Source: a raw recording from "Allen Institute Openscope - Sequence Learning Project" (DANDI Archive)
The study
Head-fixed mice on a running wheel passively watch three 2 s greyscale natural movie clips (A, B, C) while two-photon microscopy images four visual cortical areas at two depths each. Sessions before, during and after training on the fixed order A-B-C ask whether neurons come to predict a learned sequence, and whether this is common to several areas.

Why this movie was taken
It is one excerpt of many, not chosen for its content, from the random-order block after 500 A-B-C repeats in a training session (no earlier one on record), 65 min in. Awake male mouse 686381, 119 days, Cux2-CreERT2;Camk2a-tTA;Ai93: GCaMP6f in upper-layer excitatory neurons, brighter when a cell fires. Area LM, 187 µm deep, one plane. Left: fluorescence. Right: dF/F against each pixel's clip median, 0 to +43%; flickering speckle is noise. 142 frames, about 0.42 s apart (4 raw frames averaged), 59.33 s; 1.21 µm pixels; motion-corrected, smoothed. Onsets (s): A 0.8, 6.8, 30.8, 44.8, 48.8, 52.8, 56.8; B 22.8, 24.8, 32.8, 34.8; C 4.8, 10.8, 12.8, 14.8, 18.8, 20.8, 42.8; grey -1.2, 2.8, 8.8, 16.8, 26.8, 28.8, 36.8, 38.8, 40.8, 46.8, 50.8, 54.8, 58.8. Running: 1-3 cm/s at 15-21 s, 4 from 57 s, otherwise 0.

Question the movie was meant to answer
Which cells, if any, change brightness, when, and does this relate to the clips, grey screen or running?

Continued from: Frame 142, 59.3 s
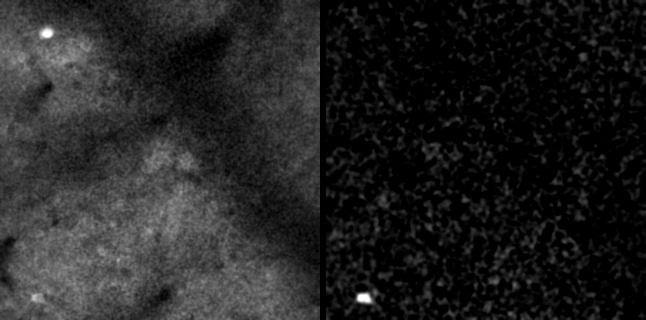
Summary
Layer 2/3 excitatory neurons in LM represented the clips through brief firing in small, changing groups, each calcium rise usually clearing within about a second. In this mouse line at most about half of single spikes are detected (about 40% under good conditions, PMC8060029), so "quiet" means without bursts. The diffuse signal rose and fell by a few per cent, over vessel shadows as much as tissue, so scattered fluorescence or screen light may add to neuropil activity.

Each clip drew its cells in a repeatable order. A: a side neuron at 0.2-0.4 s (31.1, 49.2, 57.2 s), then the soma beside the lower vessel with an upper cell and usually one across the dark band (7.6, 31.6, 45.4, 53.4, 57.6 s), then a lower-tissue soma at 1.5-1.7 s (8.4, 32.4, 58.5 s). B: an early group, then the patch-edge cell late in all four showings (24.4, 26.5, 34.5, 36.6 s). C: a cell below and beside the brightest body from 0.1 s (5.0, 10.9, 18.9, 21.0 s), then a late pair in all seven showings (e.g. 6.3, 16.4, 20.6, 44.6 s).

Grey was mostly quiet, with three exceptions: a lower-corner cell that fired as clips gave way to grey (9.3, 17.3, 47.1, 55.1, 59.3 s), irregular bouts in a central pair (18.5, 56.4 s), and one synchronous event near 28.2 s.

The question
Largely answered for the clips. Several cells rose at fixed phases of one clip and not of the others, whatever came before, favouring scene content over trained order. In a recording of the same mouse 18 days later, cells at the matching places kept their preference: the C-opening cell, the patch-edge B cell at 1.6-2.0 s, the late-A soma and the corner cell at grey. Response size varied: the C-opening cell shrank over three Cs in a row (10.9, 13.0, 15.1 s), as adaptation would predict, but not in the next C-C pair (21.0 s), and it failed at 42.9 s.

Grey mattered too. The corner cell rose within about a second of eight of nine clip-to-grey changes and at none of the three grey-to-grey boundaries, so it probably signals clip offset or the grey screen. Other grey firing, including 28.2 s, matched no stimulus change.

I saw no repeatable anticipatory firing. One cell fired just before C at 42.5 s, but not before other clips, and few transitions were sampled, so prediction is not excluded. Running explains little: most responses occurred while the mouse stood still, and later running left most cells quiet (59.3 s). The strong upper A cell at 57.2 s could include a running effect.

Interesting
1. Cells fired in turn through all three clips, such as the patch-edge cell at about 1.6-1.8 s into B. The group may track time within the clip, or simply follow its scenes; in V1, movie responses are brief episodes, stable in time but not in gain (PMC8397750). Repeatable order: sure; cause: unsure. Playing clips reversed, slowed or with shuffled scenes would separate these.

2. The lower-corner cell responded to grey after clips, with varying strength and one failure (after 50.8 s). It may sense a drop in contrast, a luminance step or the end of an expected train of clips. Response: fairly sure; cause: unsure. Clips ending in grey screens of different brightness, or in a frozen last frame, would help.

3. Different cells fired in the 28.2 s event and in the central pair's bouts (18.5, 56.4 s), so these are separate ensembles. Reactivation of trained activity is only a guess. Interictal-like events occur in some mice of this genotype (1 of 7, PMC5604087) but are larger and recur more often than this single staggered event. Low confidence. Pupil and face video over whole grey blocks, before and after training, would test it.

4. The brightest body stayed bright with only small dF/F changes, while a spot at its margin rose in B (24.0, 25.7, 35.8 s). The body may have chronically high calcium or heavy sensor expression, or be unhealthy; the spot may be a separate cell. A z-stack and calcium-independent excitation of GCaMP would help.

